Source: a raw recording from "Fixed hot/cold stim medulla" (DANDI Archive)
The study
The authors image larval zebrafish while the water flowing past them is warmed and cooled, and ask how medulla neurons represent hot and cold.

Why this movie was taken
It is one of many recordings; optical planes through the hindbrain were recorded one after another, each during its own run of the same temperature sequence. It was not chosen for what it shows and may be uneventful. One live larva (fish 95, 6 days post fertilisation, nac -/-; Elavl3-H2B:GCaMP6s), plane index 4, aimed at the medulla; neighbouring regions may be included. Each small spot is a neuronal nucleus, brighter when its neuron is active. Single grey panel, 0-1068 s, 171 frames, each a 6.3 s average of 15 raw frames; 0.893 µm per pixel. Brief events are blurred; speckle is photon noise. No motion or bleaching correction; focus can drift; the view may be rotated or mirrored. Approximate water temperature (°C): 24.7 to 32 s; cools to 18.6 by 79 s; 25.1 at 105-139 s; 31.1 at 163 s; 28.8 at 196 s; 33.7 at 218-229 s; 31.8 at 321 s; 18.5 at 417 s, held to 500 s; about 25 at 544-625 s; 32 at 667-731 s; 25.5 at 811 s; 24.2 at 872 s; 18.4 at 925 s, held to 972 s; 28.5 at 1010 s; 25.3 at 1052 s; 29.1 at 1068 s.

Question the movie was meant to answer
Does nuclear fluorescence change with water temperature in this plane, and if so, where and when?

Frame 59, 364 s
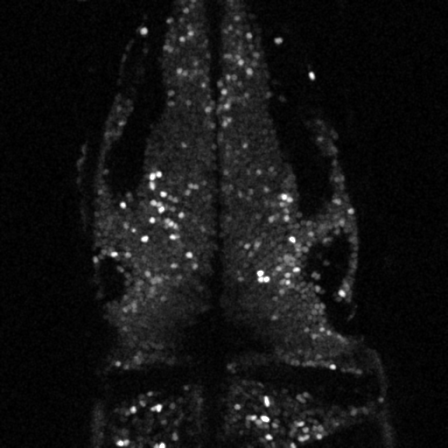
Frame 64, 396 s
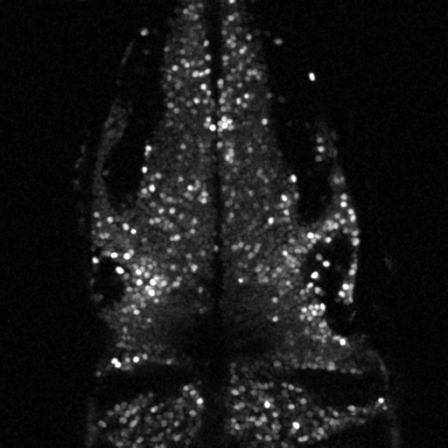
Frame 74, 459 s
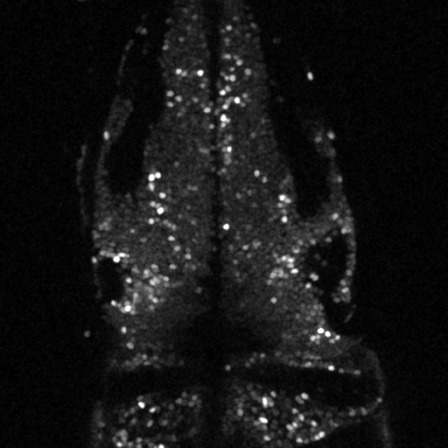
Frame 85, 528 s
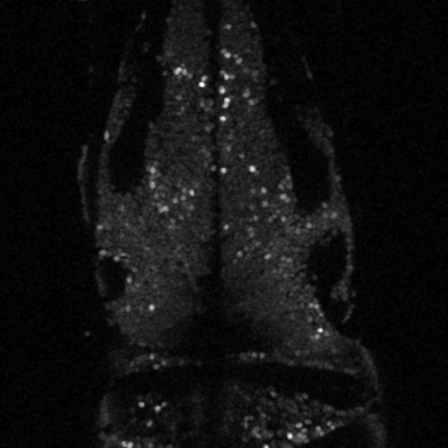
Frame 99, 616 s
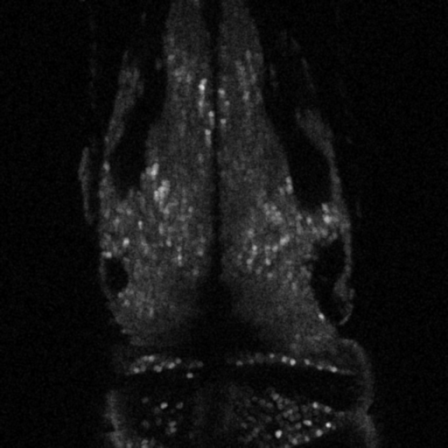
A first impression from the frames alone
A trio of neurons is active only while water cools from hot through about 26-24 °C. Seen: the trio appears around frame 54, is strongest at frames 59-61 and fades by frames 63-64 as stronger cold recruits its neighbours. It returns by frame 126, peaks at frame 129 near 26 °C and fades by frame 137. It stays dim when cooling restarts from about 24 °C. No obvious counterpart appears across the midline. Inference: these cells may signal mild cooling from warmth, or return toward a preferred temperature, rather than cold or heat level. This differs from both broad populations. Depth drift accompanies both rises, but the fades are in largely traceable planes.

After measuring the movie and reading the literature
Supposed cooling neurons also glow in heat
Three neighbouring hindbrain neurons in one fish seemed to fire only while hot water cooled, but they already glow in hot water before the cooling ramp and seem to switch on because the tissue drifts into focus; only their switch-off near 25-22 °C is clearly real.

What could not be tested comes first: the trio is never in full focus in steady heat, this movie's second heat plateau is too far out of focus to use, and no other fish shows this site. The conclusion covers three nuclei in one larva.

The first reader saw three touching nuclei light up as hot water cooled and go dark in the cold, and proposed neurons tuned to mild cooling from warmth. The cluster, both bright episodes and both fades are real. The meaning changes once tissue movement is measured.

The preparation shifts in depth with water temperature. I used the texture of surrounding dim nuclei, trio masked, as a depth gauge. The trio's plane is out of view for most hot and warming periods and returns as hot water cools. In 2 of 2 ramps the rise follows the return of focus.

The deciding frames are 45-52, near 32 °C, before the cooling ramp. Focus is partial, yet in 8 of 8 frames all three nuclei exceed anything in seven neutral or cold frames of similar focus. Their level matches early cooling at equal focus (0.216 against 0.224), and brightness tracks focus with r=0.96. None of 150 control positions behaves this way. One caution: this plateau was itself drifting down by about 0.02 °C per second.

Plane 8 of the same larva answers that caution if its cluster is the same cells. It lies where registration predicts, is bright in 9 of 9 frames while water slowly warms from 31.4 to 32.1 °C, and is dark in 5 of 5 frames of a 28.6-to-26 °C cooling. Identity is inferred from position; texture overlap is weak. Plane 8 also has one similar cell near the mirror position.

Some measurements go against a simple heat cell. The trio is dim on warming through 27-30 °C (frames 102-105, poorer depth match). The plane-8 cluster is slow to come on, 0.19 at 30-31 °C and 0.35 at 31.2 °C. Brief rises near 25-27 °C (frames 100-101, 160-161) accompany widespread brightening and movement. A lag of 20-40 s explains the first two and brings the two switch-off points to one effective temperature, 26-27 °C, but this is a post-hoc comparison; tissue, calcium and neural lag cannot be separated.

The fades are genuine dimming in a largely matched plane. The best account, about 75%, is heat-activated and probably slow neurons whose apparent cooling selectivity comes from temperature-linked focus drift in a single-plane recording. A boost during cooling or true hysteresis remains possible. Mechanism and cell type are untested. No source or closely related paper could be opened, so nothing is claimed as new.

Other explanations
1. True cooling-selective or 'return toward preferred temperature' cells: about 8%. For: the largest in-focus signal is in 2 of 2 hot-to-neutral ramps, and the first plateau was itself drifting down slowly. Against: 8 of 8 plateau frames already lit at the level of early cooling for equal focus; plane-8 cluster lit while water slowly warms and dark during mild cooling.
2. Heat-active cells with an extra boost on cooling, or true hysteresis beyond lag: about 15%. For: bright at 26-29 °C on cooling, dim at 27-29 °C on warming. Against: a 20-40 s lag suffices; depth differs between these frames.
3. Pure focus artefact, always-bright nuclei: under 2%. Against: same-plane fading in 2 of 2 ramps; dim in matched planes at frames 11-17 (0.02-0.12).
4. Display saturation or splicing: rejected as cause; saturation only flattens the peaks (about 0.05% of pixels), and changes are smooth over many frames.

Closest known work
No relevant paper was opened, so no novelty is claimed. Nearest abstracts, seen in searches but not opened:
- PMC4244806: nuclear-localised GCaMP3 imaging in larval zebrafish. Same kind of indicator; no temperature result in the abstract shown.
- PMC8687733: rat spinal wide-dynamic-range neurons responding to hot and cold. Central thermal responses, but different animal and method.
Two guessed ids for zebrafish heat-circuit papers were not in the open collection; a third, PMC6098251, opened as an unrelated dental address. From memory only (a lead): published larval zebrafish heat-imaging work describes sustained heat-ON and heat-OFF hindbrain cells; the trio would fit a slow heat-ON class. What is left as new: nothing established.

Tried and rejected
- Automated search for 'cooling-window only' cells in six movies (13, 12, 4, 3, 6 and 0 candidates): discarded, because structural match differs between the windows and drift alone can create candidates; it picked the trio itself. Its companion count, 1 of 33 heat-bright sites in the main movie also bright in both coolings, does not support a general persistent heat class but is confounded the same way.
- Matching the trio's surround into planes 13 and 14: no match.
- Fish 88 and fish 71 cannot serve as replicates of this site.
- Low-pass model: post hoc, not proof of slow dynamics.
- Raw data processing: 6.3 s averaging and 0.8 px smoothing cannot make a minute-long cluster. The single-plane recording without motion correction can, and by my reading does, produce the apparent cooling onset. The clipped display hides the true peak height and timing.

